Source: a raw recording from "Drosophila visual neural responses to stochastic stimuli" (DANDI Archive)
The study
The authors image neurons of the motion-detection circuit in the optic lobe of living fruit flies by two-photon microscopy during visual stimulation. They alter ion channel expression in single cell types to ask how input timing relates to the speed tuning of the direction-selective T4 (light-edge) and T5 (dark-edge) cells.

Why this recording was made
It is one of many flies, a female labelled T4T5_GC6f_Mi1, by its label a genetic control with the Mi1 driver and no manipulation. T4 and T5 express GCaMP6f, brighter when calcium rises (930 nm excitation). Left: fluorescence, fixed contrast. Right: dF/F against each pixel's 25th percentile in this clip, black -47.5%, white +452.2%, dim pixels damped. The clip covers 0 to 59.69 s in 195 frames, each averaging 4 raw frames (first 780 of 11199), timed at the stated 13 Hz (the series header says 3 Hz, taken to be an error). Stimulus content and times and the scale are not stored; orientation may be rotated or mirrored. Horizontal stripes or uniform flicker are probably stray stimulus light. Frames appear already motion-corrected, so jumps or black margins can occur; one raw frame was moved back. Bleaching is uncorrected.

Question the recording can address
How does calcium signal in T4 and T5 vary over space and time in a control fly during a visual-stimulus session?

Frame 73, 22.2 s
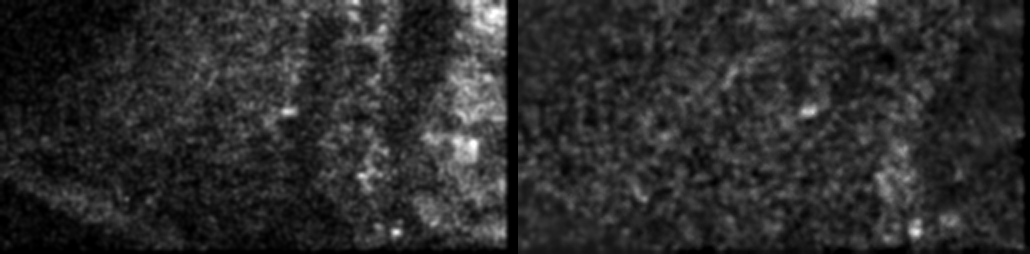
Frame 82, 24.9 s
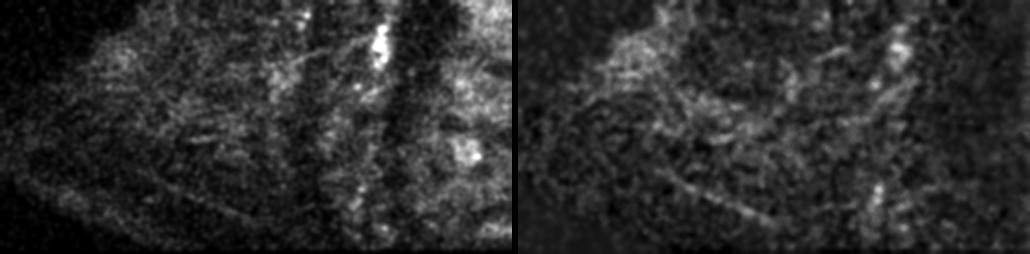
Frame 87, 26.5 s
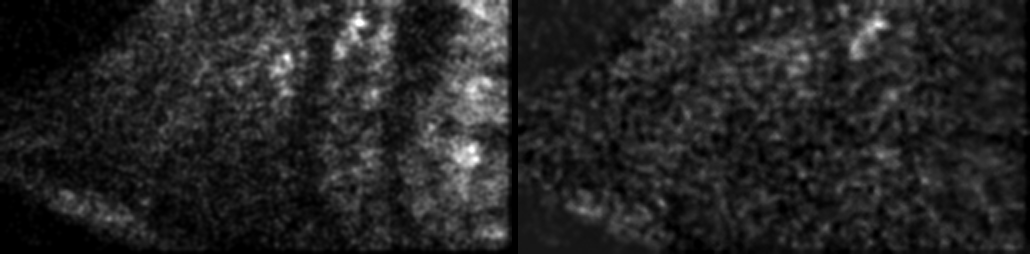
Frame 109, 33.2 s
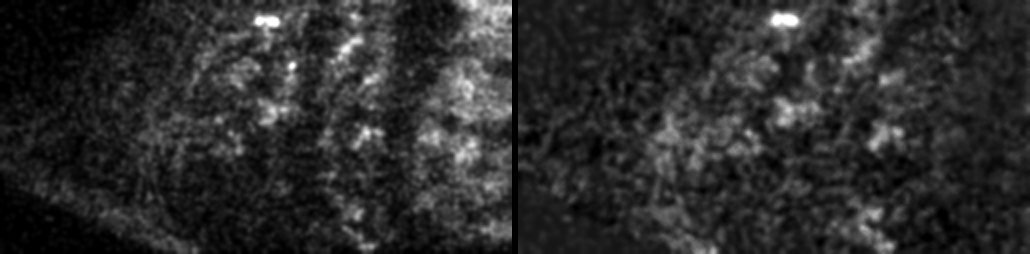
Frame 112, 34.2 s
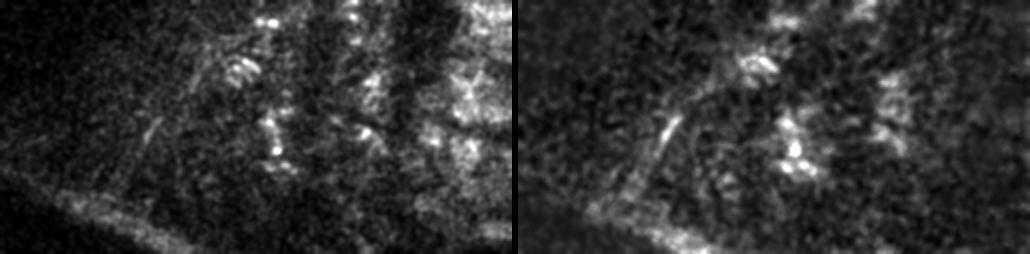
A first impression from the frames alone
The two light falls recruit the same compartments in opposite order. Seen: in the first fall the lower band (22.2-23.7 s) and straight neurite (23.7 s) respond before the upper outer margin and upper band (24.9 s). In the second fall the upper margin and upper-middle band respond first (46.2 s), then the lower band and straight neurite (47.7-49.2 s). The leading strand also differs: the outer strand at 24.9-25.5 s, the neuropil-facing side at 46.2 s. Established: T5 cells of opposite preferred direction end in different lobula plate layers, and columns are retinotopic. Inference: dark edges may have moved in opposite directions and driven different T5 subtypes. A caution is that the outer part of the band was recruited downward during the light rise at 12.3-14.5 s, so strand does not map simply onto sweep direction.

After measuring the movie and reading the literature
Two dark sweeps, partly reversed motion-cell responses
When the screen darkened twice, two parts of one fly's motion-sensing circuit swapped which lit up first, and two of five other flies showed a full reversal of order, most simply because a dark edge crossed the eye in opposite directions.

T5 cells see the world in retinotopic columns and send terminals to direction-specific lobula plate layers (established). A dark edge crossing the eye should recruit columns in order, and an edge moving back should reverse it.

The limits come first. No stimulus log is stored, so the decisive test cannot be run, and the clip holds only two falls. In this fly a reversal across the whole image is not robust: with phase-matched windows the band gradient is -0.16 and +0.30, neither significant, and smoothing or stray-light removal changes the result. My earlier, stronger gradient used windows chosen afterwards. Of 11 regions, three keep their phase, and including all gives no negative relation.

What is seen is narrower. The straight low neurite begins before the upper-left margin in the first fall (23.7 against 24.3 s) and after it in the second (47.7 against 46.2 s). Parallel lines beside the neurite show no comparable signal, and it is silent in both light rises. The swap is made by the margin, which comes about two seconds earlier in the 24 s cycle; the neurite barely shifts. The inner strand gains in the second fall, but both strands respond each time. So "the same compartments in opposite order" is true of this pair and of some band regions, not of all compartments.

Other flies supply the better evidence, and it is mixed. In 2 of 5 opened movies, 2 of 4 measurable, order along one image axis flips: -1.00 to +0.91 in rec_15983250, +0.92 to -0.77 in rec_15982587. It does not flip in rec_15982567 or in the heavily moved rec_15982527; the CT1-TNT fly could not be tested. Rises 48 s apart repeat in 3 of 3 flies, and adjacent rises reverse in 2 of 4. Together this favours opposite sweep directions, at about 80%. Two non-opposite directions remain possible.

Direction, layer identity and anatomy are inferred. Averaging four raw frames blurs but does not reorder the 1.5 s lead in the second fall; the 0.6 s lead in the first is about two frames.

The nearest paper opened, PMC8769539, already imaged T4/T5 responses to moving edges and mapped layered, retinotopic tuning. The source paper could not be opened. Nothing new remains beyond this example and the idea of inferring lost sweep direction from response order. I score it low.

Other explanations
1. Same direction, or different directions not exactly opposite (for example two axes of four), with response variability: about 15%. For: two measurable flies unreversed, main's gradient fragile, rec_15982527 changes axis. Against: near-perfect flips in rec_15983250 and rec_15982587 under the same clock; matching rises repeat.
2. Motion, focus or alignment: about 3%. For: margins around frames 70-78 and 150-155, one moved-back frame. Against: neurite and margin are 8-24 SD, parallel lines are not, quiet windows nearly empty.
3. Stray light: about 2%. Removing it changes which fall shows a gradient in main, so it matters for gradients; it cannot produce a line-shaped signal measured against its flanks.
4. Strand bias from depth or retinotopic position rather than opposite subtypes, about 55% against the layer reading. Both strands respond in both falls; early rise 1 and late rise 1 use different strands.
5. Neurite with a central receptive field explains a nearly unchanged phase; whether it is direction-selective cannot be told.

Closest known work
Nearest: PMC8769539 (opened): ON and OFF edges moved in four or eight directions while T4/T5 GCaMP6f terminals were imaged, giving layered direction tuning in retinotopic maps. Same cells, indicator, stimulus class. Differs: tuning vectors rather than activation order of compartments. Left as new: only the example of order in this recording and use of it to infer missing stimulus direction; no new biology.
PMC5582866 (opened): uniform preferred direction within each layer, edge selectivity about 0.8, retinotopic columns; no sweep order.
PMC6797552 (opened): T5 fibres turn at lobula layer 1 and lobula-to-lobula-plate sheets keep retinotopic order; anatomy only.
PMC5047565 (opened): gratings activate lobula plate regions by direction; no timing reversal.
PMC13211874 (opened): edges in four directions used to find T4/T5 ROIs.
PMC12488493 (opened): T4 retinotopy and preferred directions.

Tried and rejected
The mirrored-time argument (constant sum over eight regions) is withdrawn as main evidence: it omitted three same-phase regions and leans on one early value. The band gradient flip with tight windows did not survive phase-matched windows. Wide-window order was positive in main. A 7 SD threshold left no fall blocks in two flies. The frame-similarity ridge for the falls in the edge window was -0.08 in main and +0.23 in rec_15982567. Stray-light profiles did not reveal direction.
Averaging: frames average 4 raw frames (0.31 s) and gradients used 3-frame smoothing; this blurs times by up to about a second but acts alike on both falls, so it cannot reverse the 1.5 s order in fall 2, though the 0.6 s lead in fall 1 is near the limit. The excerpt (first 780 of 11199 raw frames) limits the test to two falls. A single optical plane may miss the early or late part of a sweep.

